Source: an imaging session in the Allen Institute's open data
# A fast sheet, a slow sheet and a small network that signals movement in mouse visual cortex

In this piece of mouse primary visual cortex, two sheets of neurons lie a nominal 33 µm apart, roughly three cell bodies, and treat a film very differently. The upper sheet answers a change of scene almost at once and loses half its activity when the film seems to settle. The lower sheet answers later and more weakly, but stays active. Moving down through that short distance changes the speed of the average response far more than moving sideways across the whole field.

Two other things stand out. About 3% of the neurons, scattered among the rest, rise and fall together and double their activity when the mouse moves, even slowly. And when the mouse stays motionless for more than half a minute, the response to the same film can slip into a different, partly repeatable version, perhaps because the eye has drifted. All of this comes from one session in one mouse.

## The circuit and the experiment

In the textbook account, signals from the eye pass through the thalamus and enter primary visual cortex mainly in layer 4, a band of small, tightly packed neurons. Layer 4 drives layers 2 and 3 above it, and these drive the larger output cells of layer 5 below. Inhibitory neurons, a minority in every layer, regulate this flow and relay information about the animal's own state.

The mouse, a female of seven months, carried a calcium indicator expressed broadly in excitatory and inhibitory neurons. The indicator, jGCaMP8s, was tethered to ribosomes so that it stayed mostly in cell bodies. A two-photon microscope followed eight stacked planes, each 400 µm square, at nominal depths of 57 to 310 µm, about 11 times a second. They held 2,867 neurons after likely duplicates and cells at the image border were set aside. Activity here means calcium signals, or the firing inferred from them.

The mouse watched films for 76 minutes, head-fixed on a wheel, with no task and no reward. It saw 55 clips once each and, midway through, one 81-second film 20 times in a row. It ran for 22% of the time, mostly in four long spells. Neither the pictures nor a record of the eye was available, so statements about what the film showed or where the mouse looked are inferences.

## Nearly every neuron follows the film, each in its own way

All but one of the detected neurons, a sample that favours active cells, repeated their response to the film better than chance. The typical cell did so loosely, with a correlation of 0.28 between two showings. Together the cells were precise. Their joint pattern on a single showing identified the correct 0.3-second moment, out of 270, 82% of the time, and 100 randomly chosen cells managed 46%. Total activity was the same on the twentieth showing as on the first.

Superficial neurons were the choosiest. On a sparseness scale from 0, for equal activity throughout the film, to 1, for activity at a single moment, the median fell from 0.85 at 86 µm to 0.70 at 233 µm, then recovered to 0.75 at 310 µm. Barely reliable cells, with a correlation below 0.1 between showings, made up 23% of neurons at 86 µm but only 2% at 200 to 272 µm.

Neighbours had little in common. Average film responses correlated at 0.053 for cells 20 to 50 µm apart in one plane, and at 0.035 for cells more than 300 µm apart, against 0.79 for a cell with itself. Sideways distance explained only about 0.1% of the variation in similarity. This fits the familiar arrangement in mice, where cells that prefer different features are intermingled. The faint slope probably reflects the gradual shift in the part of the screen that each cell sees.

## A fast sheet lies directly on a slow one

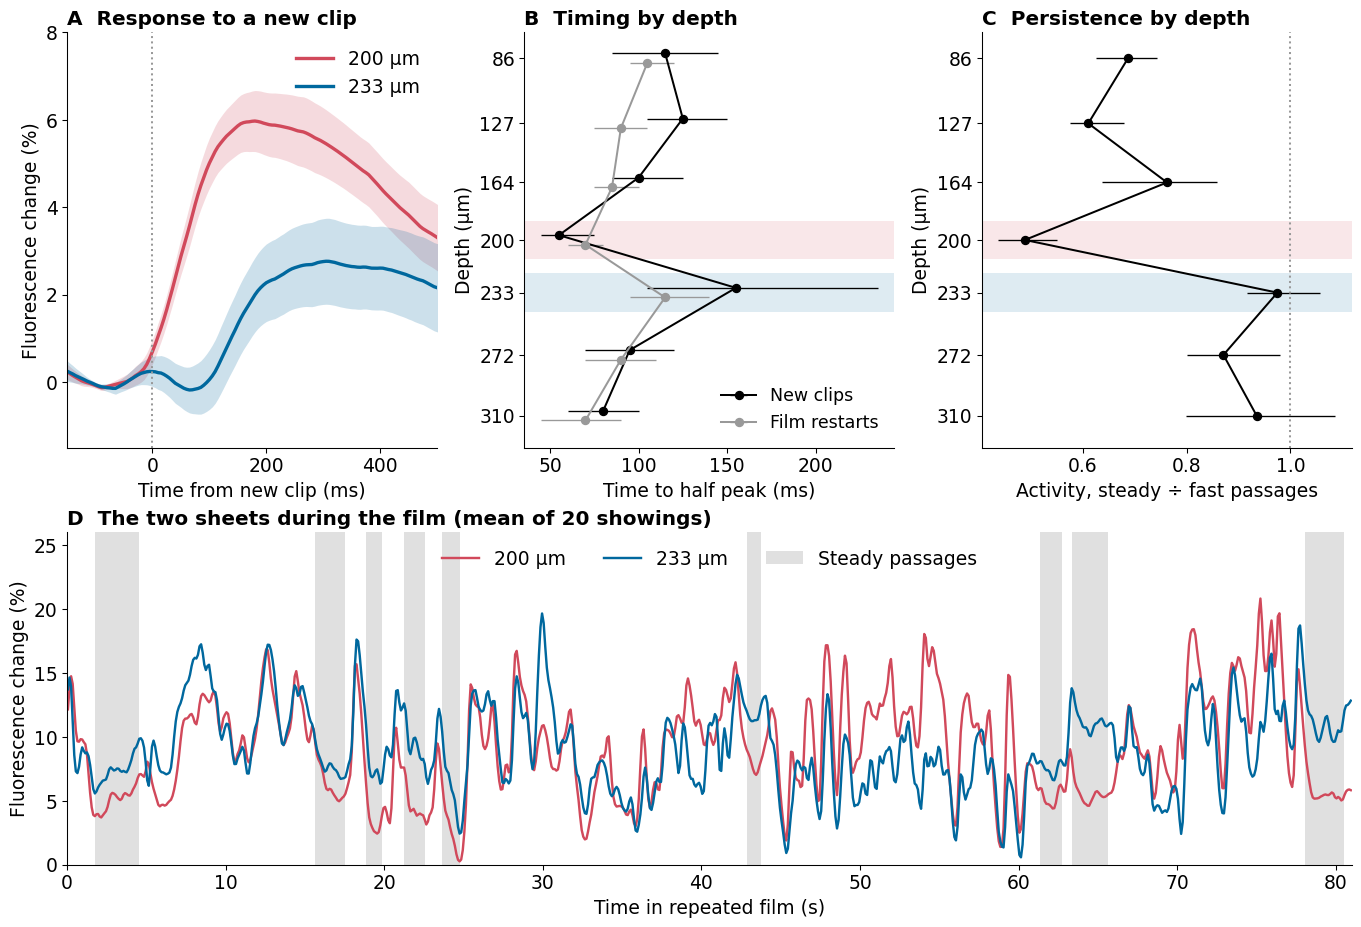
When a new clip began, the average response at 200 µm reached half its peak in about 55 ms (panel A; 95% interval 45 to 75 ms over 54 clip changes). The response at 233 µm, only half as large, took about 155 ms (105 to 235 ms). The planes above took 100 to 125 ms. Below the slow sheet, responses quickened again, to 95 ms at 272 µm and 80 ms at 310 µm (panel B). By 70 ms after the change, 21% of cells at 200 µm had reliably increased their activity. Only 4% had done so at 233 µm, close to chance. The slow sheet's most responsive fifth took about 115 ms, as did their counterparts at 127 µm, so the more exceptional sheet is the fast one.

The gap between the two sheets appeared in all four quarters of the field, when the mouse was still, and in uncorrected fluorescence. It appeared again at the 19 restarts of the repeated film, with times of 70 and 115 ms. Scanning order cannot account for it, because the fast sheet led the plane scanned at the same instant, while the slow sheet trailed its own partner.

The size of the gap does depend on the stimulus. During continuous viewing, the slow sheet lagged the fast one by only about 15 to 35 ms, much as the uppermost planes did. These differences are mostly finer than the 93 ms between images and emerge only from averaging, so their order is more secure than their exact values.

The likeliest reading is that the fast sheet receives direct thalamic input and belongs to layer 4. Its cell bodies were small and crowded, about 10.7 µm across, although so were those at 127 and 164 µm. Those at 272 and 310 µm were sparser and larger, 12.4 and 13.0 µm, like cells of layer 5, parts of which also receive thalamic input. These depths are unusually shallow for those layers. The tissue may have been compressed or the depth scale may be off, so the layer names are guesses.

## The slow sheet stays active when the scene settles

The repeated film contained passages in which the pattern of activity in the other six planes hardly changed from one half-second to the next. These steady passages, the steadiest fifth of the film, were probably nearly static shots. They can be compared with the two fifths in which the pattern turned over fastest.

During steady passages the median neuron at 200 µm had 49% of the activity it showed during fast ones. At 233 µm it had 97% (panels C and D). The two sheets differed in this direction on all 20 showings, with the mouse at rest, and in every quarter of the field, although the fast sheet's value ranged from 37 to 70% between quarters. Planes above the fast sheet kept 61 to 76%, and the two deepest kept 87 and 93%.

Speed and persistence were linked in single cells too. Within the fast sheet, the neurons that answered a new clip most promptly tended to fade most in the steady passages of the repeated film (rank correlation −0.47). The sheets were mixtures, however. About a quarter of cells in the fast sheet preferred steady passages, as did half of those in the slow sheet.

One possible mechanism is that the fast cells inherit a brief, adapting drive from the thalamus, while the slow cells depend on more sustained thalamic input or on excitation from within the cortex. Early inhibition might also hold the slow cells back, but they showed no reliable dip before their rise. Their cell bodies were as small as those of the fast sheet, so they could be a lower tier of layer 4 or the top of layer 5. Electrical recordings in mouse visual cortex have identified a possible transitional group at that border (Senzai and colleagues, 2019, PMC6367010). Whether it is the same population is unknown.

## Ninety-four scattered neurons fluctuate together

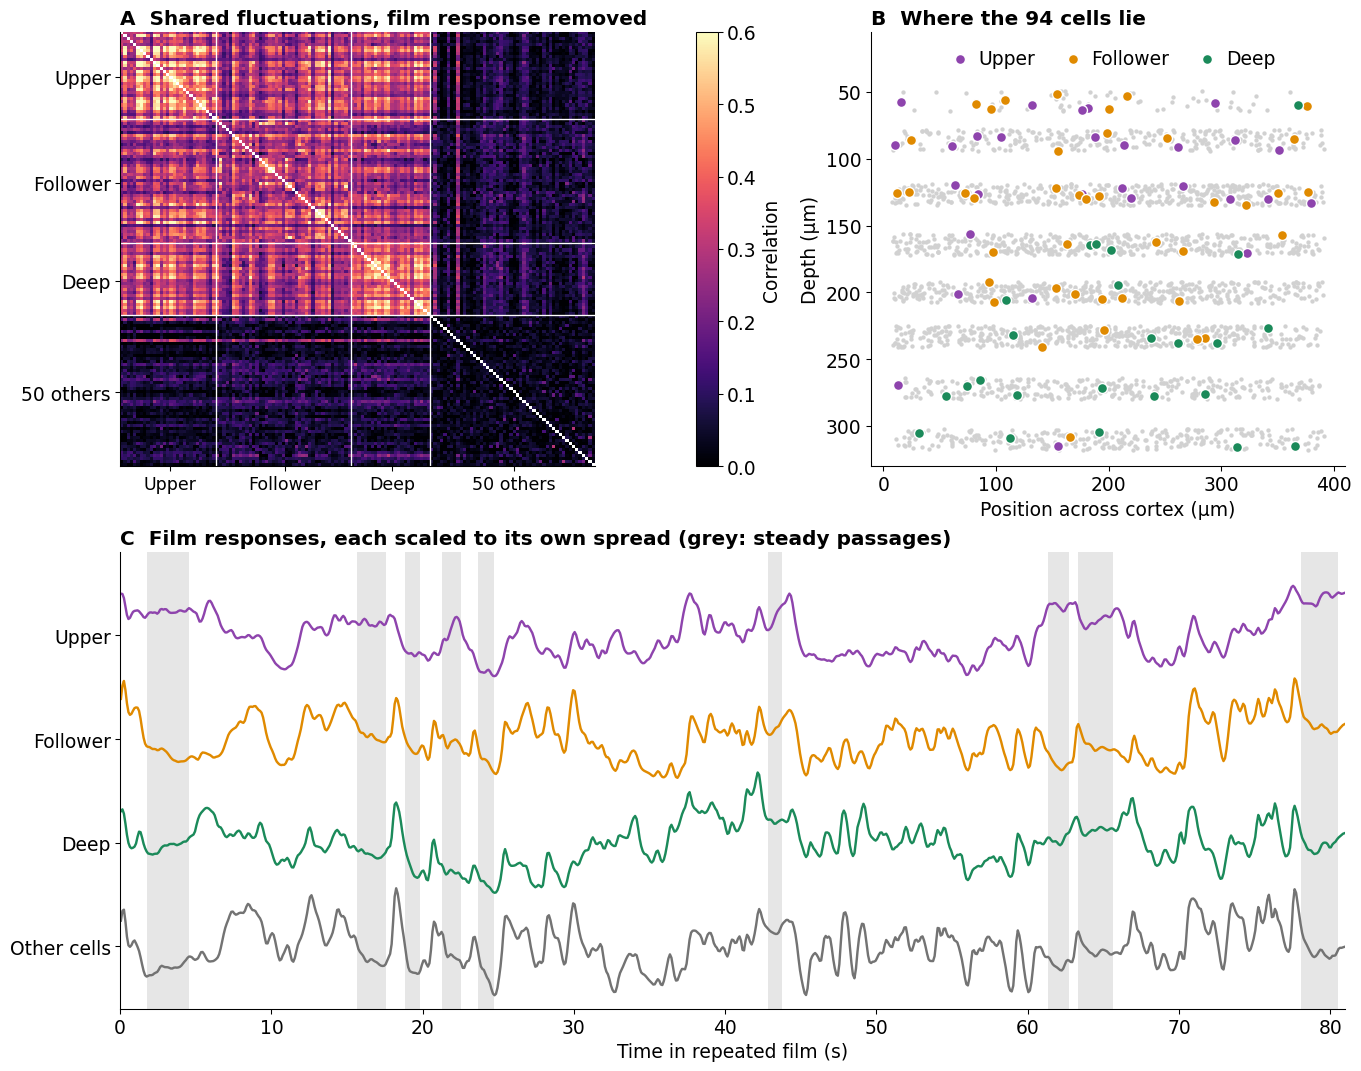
Most neurons fired in isolated bursts and were nearly independent of each other. With the average film response taken away, their remaining fluctuations correlated at only 0.04. Ninety-four neurons, 3.3% of the total, behaved differently. Their signals rose and fell almost continuously, and they correlated with one another at 0.31 (panel A). They were picked out by their joint activity during the clips seen once, and these values come from the separate, repeated film. This network has no sharp edge, and other reasonable criteria give about 50 to 100 members.

They fell into three overlapping groups, with correlations of 0.30 to 0.40 inside each and only slightly less between them. Members more than 200 µm apart were almost as tightly coupled as close neighbours, which could reflect shared input rather than direct connections. Coupling within groups remained at 0.24 to 0.30 while the mouse was still. It remained at 0.16 to 0.29 after allowing for running, overall activity and the glow of surrounding tissue. Other unbursty cells mostly had noisy signals, but the 30 or so with comparably clean ones correlated at only 0.14.

The groups differed in position and in what they did with the film (panels B and C). An upper group of 29 cells lay mostly at 127 µm or shallower and favoured the steady passages. Its median cell was 1.8 times as active in them as in fast ones, and 26 of the 29 leaned that way. The ordinary neuron's ratio was 0.75. A follower group of 41 cells tracked the summed film response of the ordinary neurons. A typical follower correlated with that sum at about 0.57, against 0.22 for a typical ordinary cell. A deep group of 24 cells lay mostly at 233 µm or below, and its cells, like those of the upper group, tracked the crowd only weakly, at about 0.3.

These are probably inhibitory neurons. In other work, identified inhibitory cells show just such frequent, unbursty calcium activity, and those containing parvalbumin track the summed activity of nearby excitatory cells (Dipoppa and colleagues, 2018, PMC5946730). Inhibitory cells containing the peptide VIP are active during locomotion, favour weak stimuli and are suppressed by strong ones (Millman and colleagues, 2020, PMC7591255). The upper group therefore resembles VIP cells, and the followers resemble parvalbumin cells. The deep group has no obvious match.

No marker confirms any of this. The upper and follower groups merged when judged from the early clips alone, so they might be two kinds of one cell class. Ninety-four cells are also too few to be all the inhibitory neurons in this volume.

## Running doubles the small network and nudges the typical cell

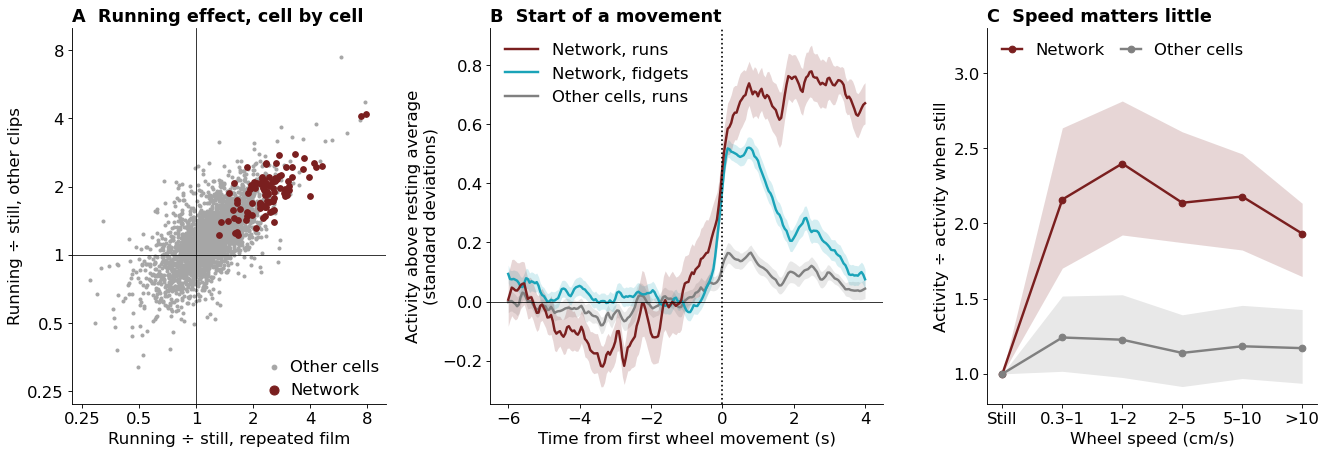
At matched moments of the film, running raised the activity of the 94 cells by a median factor of 2.2, and 93 of them increased significantly. The deep group gained most, a factor of 2.5. The median ordinary neuron gained only 16%. Its response to the moments it favoured at rest also grew by about 16%.

That modest average concealed lasting individual differences. Running significantly raised 36% of ordinary neurons and lowered 9%, where chance would give 2.5% each. About 5% at least doubled, so strongly driven cells were more numerous outside the network than in it. A cell's running effect during the repeated film predicted its effect during the other clips, with a rank correlation of 0.65 (panel A). Of the cells that running suppressed in the film, 84% were also less active during running in the clips. The effect thus belongs largely to the cell and carries across pictures.

Running added little to the information the whole population held. The moment of the film could be identified 84% of the time during running and 82% at rest. The tissue as a whole dimmed by about 2% during running, possibly from changes in blood volume, which makes the small average gain less certain. About nine in ten network cells brightened despite it.

A well-known proposal is that running excites VIP cells, which silence other inhibitory cells and so release the excitatory ones. During visual stimulation, however, running is known to raise activity in all three main inhibitory classes (Pakan and colleagues, 2016, PMC5030095). The rise in all three groups fits that second picture, although any inhibitory cells silenced by running could have been missed. If the 94 cells are inhibitory, their doubling may be what keeps their neighbours' typical gain so small.

## The network marks even a fidget, and climbs before a run

The mouse made 126 fidgets, which typically moved the wheel about a centimetre. The network jumped abruptly, reaching half its response about a tenth of a second or less before the wheel moved, and subsided over two to three seconds (panel B). In the first second a fidget evoked nearly 60% of the response to a real run. The network's activity was about twice its resting level whether the wheel crept at under 1 cm/s or turned at over 10 cm/s (panel C). These cells signal the fact of moving much more than its speed.

The mouse also started 19 runs from at least four seconds of stillness. Between 1.0 and 0.2 seconds before the wheel first moved, the 94 cells had already risen 0.26 standard deviations above their level a few seconds earlier, a third of the rise they reached in the first second of running. The climb was present before 15 of the 19 runs. Ordinary neurons rose by 0.07.

Fidgets had no such build-up in the calcium signal (−0.01 standard deviations), but the contrast is only suggestive. Runs followed longer pauses and began from a lull, with the network about 0.16 standard deviations lower than before fidgets. Allowing for this halved the difference and left it borderline (p ≈ 0.05), so part of the climb may be recovery from the lull.

The wheel was nearly still before both kinds of movement, and movements did not cluster at particular moments of the film. A plausible source of the slow climb is rising arousal, delivered by acetylcholine or noradrenaline, with a faster movement-related input producing the jump. The early rise need not be a motor plan. Whisking or a change of posture could have preceded the first step unseen.

## Long rests bring a second version of the film response

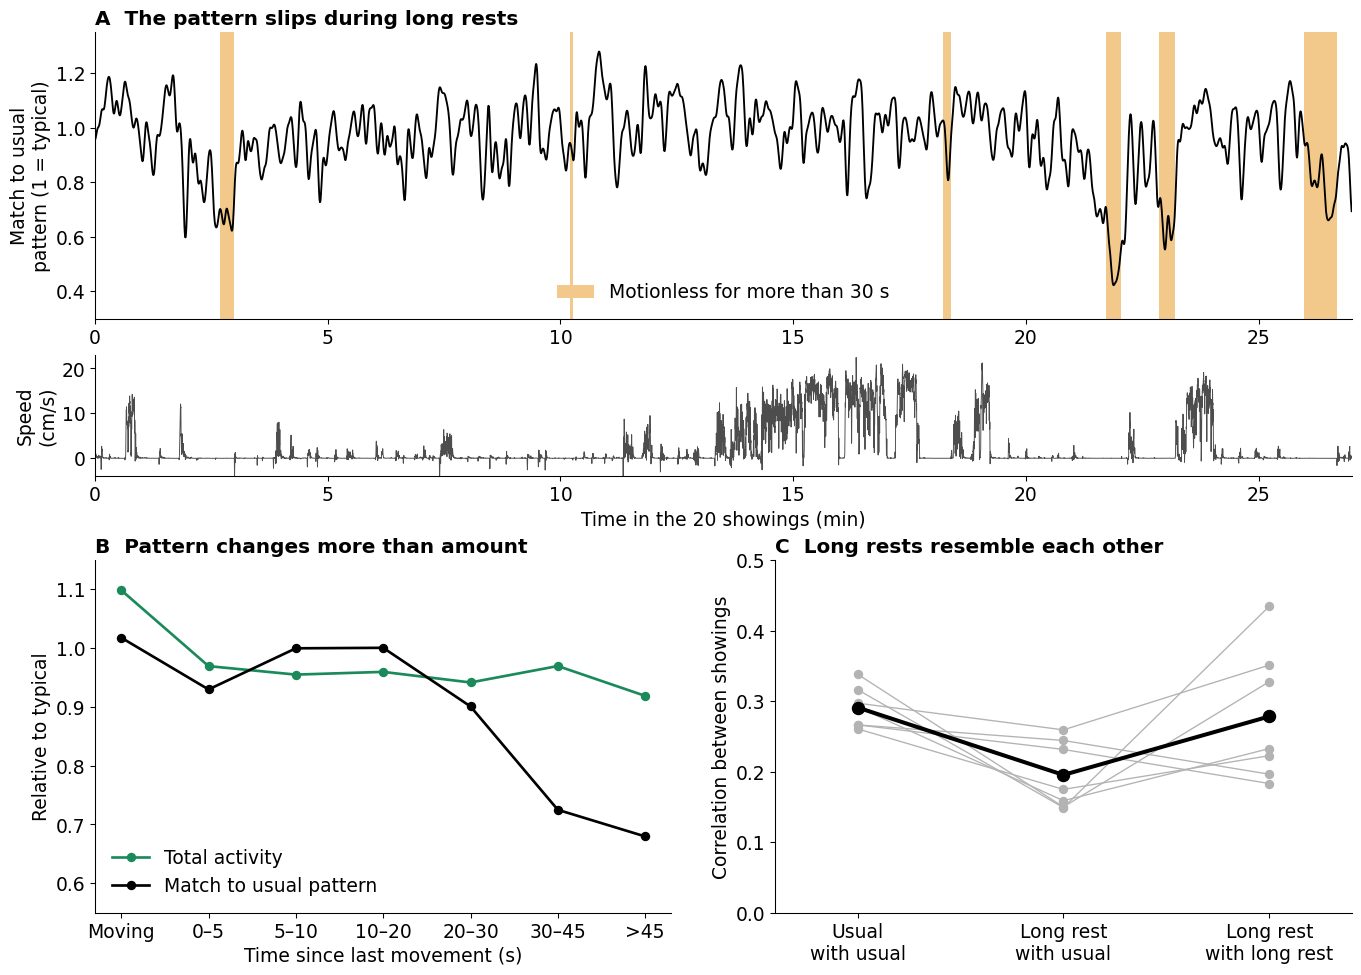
During the repeated film the wheel stayed motionless for more than 30 seconds on six occasions. For the first 20 seconds of a pause, the pattern across neurons matched the usual pattern for that moment of the film about as well as ever. Beyond 30 seconds, a boundary suggested by the data, the match fell to 71% of its typical value (panels A and B), lower than for any time-shifted placement of the same rests. The fall was clear in four rests and slight or absent in the two shortest. Identification of the film moment dropped from 84% to 65%.

The neurons had not gone quiet. Total activity was 95% of its average, the same as in short pauses. Nor had they simply become noisy. Where two long rests happened to cover the same part of the film, their patterns correlated at 0.28 on average, against 0.20 for a long rest and an ordinary showing (panel C). This resemblance held in five of seven pairs, the exceptions both involving the shortest rest. In the clearest case, two rests 19 minutes apart correlated at 0.43 with each other and 0.15 with ordinary showings. That pair lifts the average, however. The median pair reached 0.23, short of the 0.29 between two ordinary showings.

In five of the six rests the usual pattern returned within seconds of the next clear movement, the match rising from 61–78% to 87–110%. Movement after ordinary pauses brought no such improvement. A slipping focal plane is an unlikely cause, since the cells kept their relative resting brightness (correlation 0.997), and shallow and deep planes changed about equally. A simple delay in the response did not explain the mismatch either.

The most economical guess is that the eye drifts to a resting position as the mouse relaxes. Each neuron would then see a different part of the picture and respond faithfully to that. Head-fixed mice make their quick eye movements together with attempted head movements (Meyer and colleagues, 2020, PMC7284311), which could explain why moving restores the pattern. A drowsy state that changes the selectivity of thalamus or cortex is the main alternative. With six episodes and no view of the eye, this session cannot choose between them. It does suggest that some of what looks like unreliability in a resting animal is a different answer to the same film, and one that can recur.

